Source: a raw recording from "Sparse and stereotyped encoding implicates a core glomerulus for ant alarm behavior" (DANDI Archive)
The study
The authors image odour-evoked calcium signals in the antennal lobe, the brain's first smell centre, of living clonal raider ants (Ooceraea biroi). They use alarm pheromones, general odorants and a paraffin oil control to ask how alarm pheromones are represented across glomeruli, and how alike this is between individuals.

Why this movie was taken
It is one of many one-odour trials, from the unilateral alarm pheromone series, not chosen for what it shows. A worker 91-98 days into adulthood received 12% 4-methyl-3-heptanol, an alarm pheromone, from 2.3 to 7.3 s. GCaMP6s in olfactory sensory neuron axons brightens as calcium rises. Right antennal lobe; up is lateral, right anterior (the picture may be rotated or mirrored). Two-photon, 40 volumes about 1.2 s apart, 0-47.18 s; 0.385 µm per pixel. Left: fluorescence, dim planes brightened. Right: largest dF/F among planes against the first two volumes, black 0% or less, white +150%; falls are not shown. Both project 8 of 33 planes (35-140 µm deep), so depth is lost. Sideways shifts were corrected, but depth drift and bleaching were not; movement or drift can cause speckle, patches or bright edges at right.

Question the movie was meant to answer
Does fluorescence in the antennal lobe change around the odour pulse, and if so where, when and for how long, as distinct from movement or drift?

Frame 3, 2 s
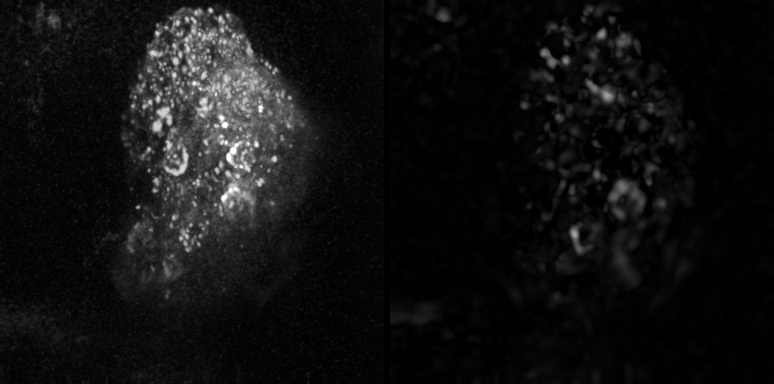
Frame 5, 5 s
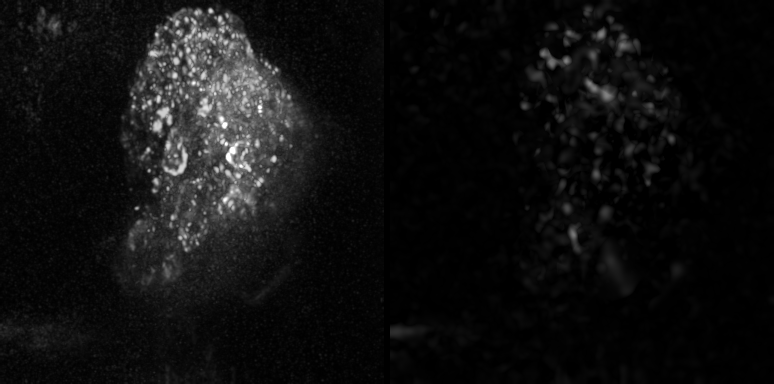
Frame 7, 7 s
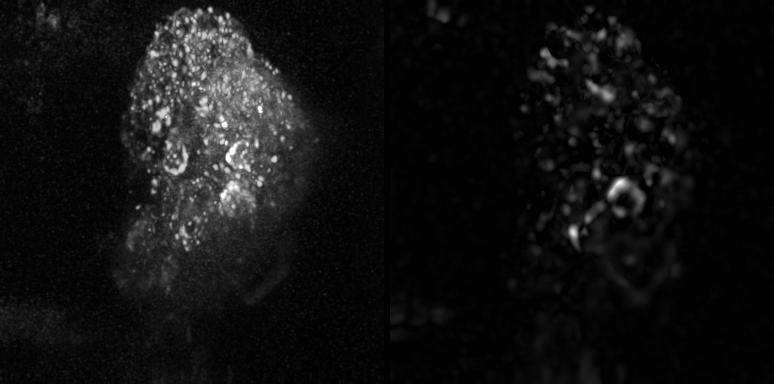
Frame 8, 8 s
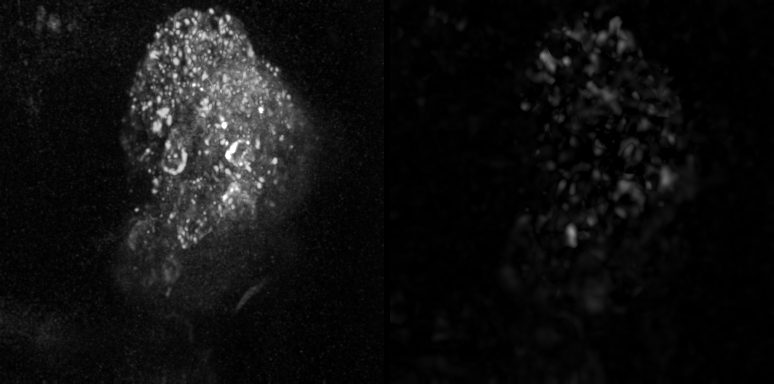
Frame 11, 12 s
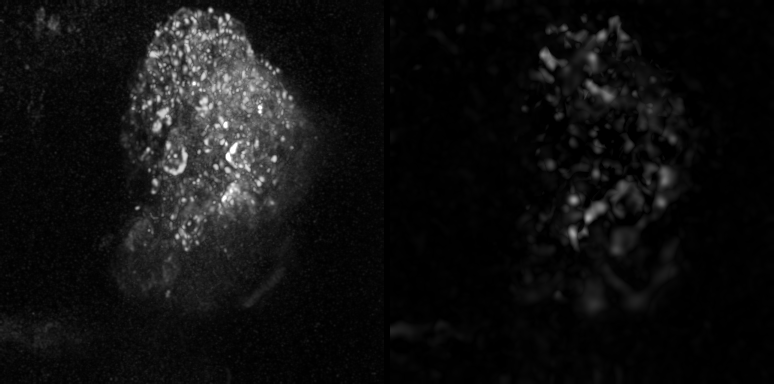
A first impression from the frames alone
The odour-timed rise may be an offset or valve-closing response rather than late onset input. The edge patch is dark in the volume labelled 6 s and first bright in the volume labelled 7 s (about 7.26 s by frame number); the pulse ends at 7.3 s. If labels mark the start of each volume, the first bright volume was scanned almost entirely after odour closed. The notes read this as a late response during the pulse. Input triggered by odour removal, or by the airflow change at valve closing, fits equally well. Insect sensory neurons are known to give both prolonged and offset responses. The repeat trial mentioned in the notes also rose at about 6-9 s, so the timing is probably not chance. Delayed odour delivery is the simplest rival.

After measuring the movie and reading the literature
Ant smell response probably starts before odour ends
A spot in an ant's smell centre brightens close to the moment an alarm scent is nominally switched off, but in one of two matching trials from the same ant it starts faintly earlier, so a delayed ordinary response is more likely than a reaction to the scent stopping, although the decisive tests could not be run.

The tests that would settle this could not be run: a longer pulse, paraffin oil in the same ant, a measured odour trace, and the exact scan time of the patch's plane. What follows concerns one ant.

The first reader saw something real. A patch at the lobe's edge is dark in the volume starting at 6.05 s, about half risen in the one starting at 7.26 s and near plateau in the next, then fades slowly. It shows in raw fluorescence, and does not follow the neighbouring ring, which flashes with background haze as tissue moves. The upper-tip spot is marginal in the main movie.

Does the patch answer odour arrival or removal? In the repeat trial (same ant, same dose) its first trace is in the volume spanning 6.05-7.26 s, before the nominal closing at 7.3 s. That is 1 of 2 same-dose trials. The step is about a fifth of plateau, above 99.4% of lobe pixels and patch-shaped. A further test supported it: shape-weighted raw fluorescence is 0.17 of plateau against an SD of 0.06, and movement indices predict at most 2.3 of the 13 grey levels.

The clock also weakens the claim. The record puts the trigger at 3 s for 5 s, so most of the supposedly post-odour volume may lie inside the pulse. The companion paper treats volumes 1-5 as baseline, before responses are typically detected, and counts from volume 6. A start at volumes 6-7 is thus expected; that the lag comes from delivery and indicator is inference.

Against this reading: the main movie and the heptanone trial show no volume-6 signal; the early increment is centred about 2 px off the patch; the repeat's tip spot is first clear at 8.47 s or later, after closing on either clock, and a deep blob rises mainly then. Those could be weaker responses crossing threshold, or an offset component. None of the 3 other ants could be matched.

Could processing make it? The right panel takes the largest change among 8 of 33 planes against two baseline volumes and hides falls, so it creates speckle and could mix depths; raw fluorescence, also a projection, shows the same patch, so the patch itself is unlikely to be made this way. But projection hides the plane's scan time, and 1.2 s sampling alone can make a gradual onset look locked to closing.

The nearest opened papers are PMC11265976, for ordinary timing in this ant, and PMC5960692, for off and prolonged responses in fly axons. The source paper could not be opened. Nothing new is established; I leave 8% for odour removal.

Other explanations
1. Response to odour removal: about 8%. For: main-movie timing (1 of 2 trials); tip spot of the repeat first clear at frame 8; lower blob mainly at frame 8. Against: patch onset in frame 6 of the repeat; the record's 3-8 s clock; routine start at volume 6 in this laboratory. The frame-8 structures may equally be weaker or slower responses crossing threshold later, and the tip spot sits among movement speckle.
2. Airflow or mechanical input at valve closing: about 3%. Same timing evidence against; the companion methods describe redirecting the same stimulus air and screening for a flat baseline with paraffin oil. Not tested here.
3. Depth movement producing the patch: about 3%. For: strong movement in this movie. Against: no correlation with ring or haze, sustained, in raw fluorescence, repeats in 1 of 1 matching trial.
4. Slow recruitment inside the animal rather than slow delivery: about 2% as sole cause; not separable without an odour trace.

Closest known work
Nearest opened: PMC11265976. Same species, laboratory, indicator and odours; responses typically begin after volume 5, peak averaged over volumes 9-14. Differs: other ages and doses; onset versus offset not tested.
PMC5960692 (opened): fly receptor neuron axons sorted into on, off and prolonged calcium responses, with pulse length varied. Same kind of response as proposed; other species and odours.
PMC11449909, PMC3499765 (not opened): pulse duration coding and response dynamics in moth and fly receptor neurons.
PMC10334690 (source; could not be opened).
Left as new: nothing established; only an untested possibility of an offset component in an ant glomerulus.

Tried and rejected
Exponential-rise fits: depend on rise constant and unknown plane time. Plain left-panel disc ratio for the repeat's frame 6: below its noise; replaced by a shape-weighted measure, which gives about 3 SD. Step-onset search over all movies: finds the visible patch strongest at frame 7 in both same-dose trials, but movement gives many false steps in other4, other2, other3 and other5. Main movie and heptanone at frame 6: no rise above earlier variation. Neighbouring ring as an odour response: rejected, recurs with movement. One guessed preprint id was an unrelated paper.

